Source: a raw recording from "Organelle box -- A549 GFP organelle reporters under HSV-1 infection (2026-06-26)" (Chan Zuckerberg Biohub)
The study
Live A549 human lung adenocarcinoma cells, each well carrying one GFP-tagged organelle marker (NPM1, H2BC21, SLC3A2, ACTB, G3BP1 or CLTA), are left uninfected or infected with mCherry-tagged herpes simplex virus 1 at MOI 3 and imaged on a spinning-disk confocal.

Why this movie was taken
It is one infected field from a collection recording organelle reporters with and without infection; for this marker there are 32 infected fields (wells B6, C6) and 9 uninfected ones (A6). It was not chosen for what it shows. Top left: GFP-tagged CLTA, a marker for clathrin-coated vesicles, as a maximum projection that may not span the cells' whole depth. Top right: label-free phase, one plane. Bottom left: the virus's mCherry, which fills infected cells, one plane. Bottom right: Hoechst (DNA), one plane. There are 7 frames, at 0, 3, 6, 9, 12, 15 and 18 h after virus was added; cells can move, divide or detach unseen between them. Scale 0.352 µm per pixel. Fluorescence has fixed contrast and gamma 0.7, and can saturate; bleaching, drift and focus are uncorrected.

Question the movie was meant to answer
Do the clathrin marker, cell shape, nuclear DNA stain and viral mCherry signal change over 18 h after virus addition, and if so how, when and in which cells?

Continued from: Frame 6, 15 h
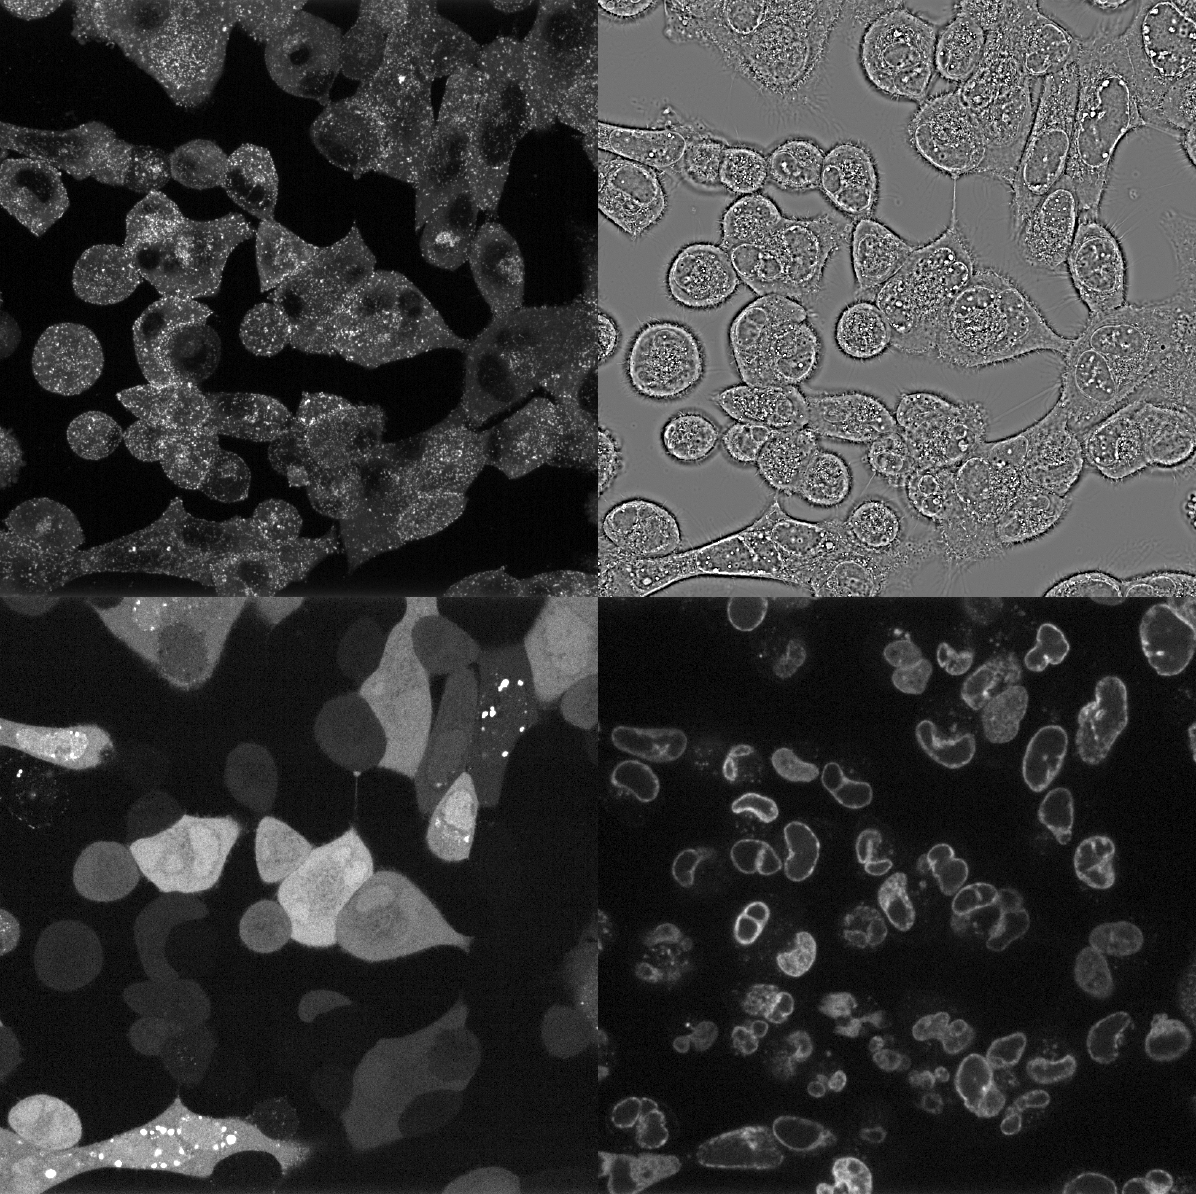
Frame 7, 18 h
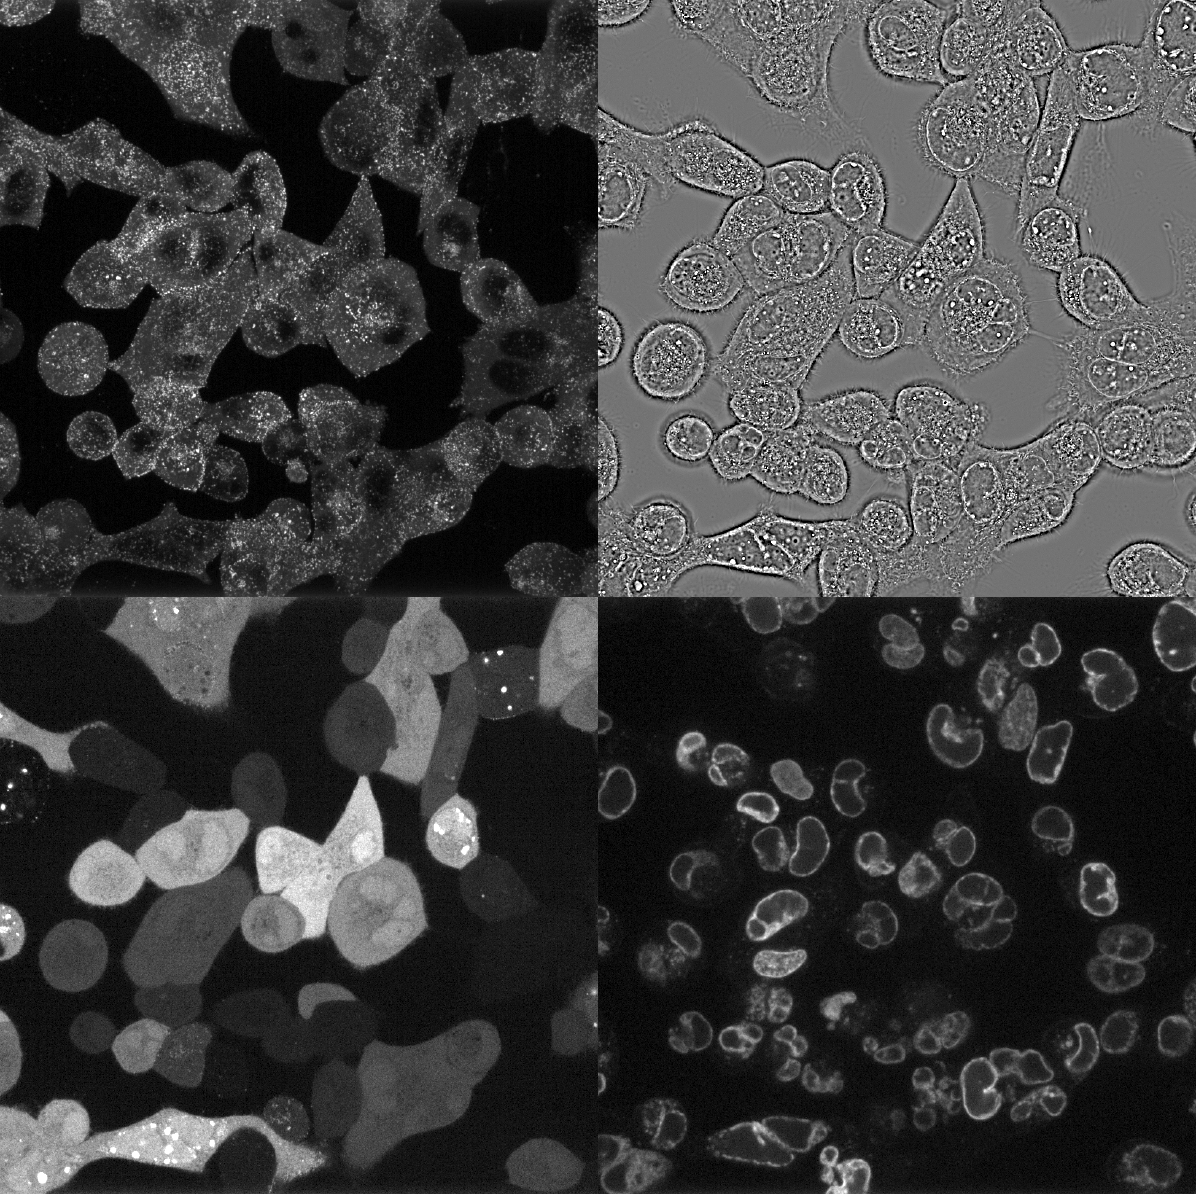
Late infection now looks like intensifying expression with local merging, not lysis: most cells remain attached, and nearly every nucleus lies in an mCherry-positive cell. The round cell left of the oval cell has brightened about threefold, while the oval cell itself is level.

Some adjoining pairs unequal at 15 h now have similar mCherry with little visible boundary, including the central cell with its left neighbour. The clearest case is the crescent-shaped cell, which has become a broad, evenly filled cell containing two nuclei, where a dark cell had been tucked against it. That dark cell was also poor in CLTA at 15 h, and this difference has gone too. Two independent markers evening out together favours fusion, probably by viral glycoproteins, over separate expression in two cells; overlap is not excluded.

The central cell's right neighbour has withdrawn its process. Its nucleus is divided by DNA septa, and mCherry fills several DNA-poor lobes, strengthening the replication-compartment reading. The oval cell shows a similar match.

CLTA puncta persist in bright and dim cells, so clathrin coats are not lost. Puncta gather around the right neighbour's nucleus and between the oval cell's nuclei, but compact juxtanuclear clusters are about a third as numerous as at 3 h. Two uninfected fields keep theirs through 18 h, so their loss goes with infection, although cell contraction could contribute.

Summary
HSV-1 converts a flat A549 layer into retracted cells making viral protein, each on its own schedule. At 0 and 3 h, clathrin occupied scattered puncta and juxtanuclear clusters, probably TGN and endosomes, with no visible mCherry. At 6 h two cells were faintly positive, a few nuclei were hollow and the layer began to open, while a mCherry-dark cell with condensed chromosomes suggested continuing division. Positive cells rose to about fifteen at 9 h, nearly thirty at 12 h and nearly fifty at 15 h; by 18 h nearly all nuclei lay in positive cells. Retraction cut cell cover from about 98% at 3 h to 63% at 12 h, including among dark cells. Nuclei increasingly held DNA in rims and septa around dark interiors, as expected when expanding replication compartments push host chromatin to the periphery (PMC6832731); from 12 h mCherry was enriched over some DNA-poor lobes. Rounding was partly reversible, and most cells remained attached at 18 h, some apparently merging. Clathrin puncta persisted throughout, while compact juxtanuclear clusters became about a third as numerous, some individual cells keeping or transiently showing them.

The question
Yes for all four, with different certainty. Viral mCherry is absent at 0 and 3 h, barely visible at 6 h, then brighter and in more cells to 18 h; early starters keep brightening to 15 h. Cell shape changes most between 6 and 9 h, in positive and dark cells alike. Hollow nuclei rise from none at 0 and 3 h to about 7% at 6 h, 30% at 9 h, half at 12 h and nearly three quarters at 18 h; pre-existing lobed nuclei and focus complicate individual cases. Clathrin puncta keep their density, but compact clusters fall from about 38 at 3 h to 18 at 9 h and 12 at 18 h, without clearly tracking a cell's mCherry; the projection hides depth. Two other infected fields, one from another well, show the same four trends. Two uninfected fields show no mCherry, gain cover as they fill gaps, have no hollow nuclei and keep their clusters. So the changes go with infection, although the uninfected fields come from one well that began sparser, and contraction itself could disperse clusters. Overall Hoechst brightness also falls without infection, so that fall is not evidence of a viral effect.

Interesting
1. Retraction and hollow nuclei appear in cells with little or no mCherry: at 9 h about one in six nuclei in dark cells is hollow, against none in uninfected fields, and some rounded dark cells later become positive. Cytopathic change probably precedes detectable reporter; stress from infected neighbours is less likely but possible. Test: stain ICP4 and ICP8 at 6–9 h, with uninfected wells at matched density.

2. Adjoining cells come to share mCherry intensity between 15 and 18 h, and the crescent-shaped cell and its dark partner, which also differed in CLTA, become one evenly filled cell with two nuclei. Glycoprotein-driven fusion is the best reading, but overlap is not excluded; confidence is moderate. Test: image every few minutes with a membrane dye, mix two differently labelled cell populations, or use a gB-deficient virus.

3. A subset of positive cells carries bright mCherry granules, clear from 9 h, some while well spread; another infected field from each well shows them too. They could be lysosomes retaining acid-stable mCherry, or viral protein aggregates. Their presence is certain, their identity unknown. Test: co-label LAMP1, neutralise lysosomes with bafilomycin, and use correlative electron microscopy.

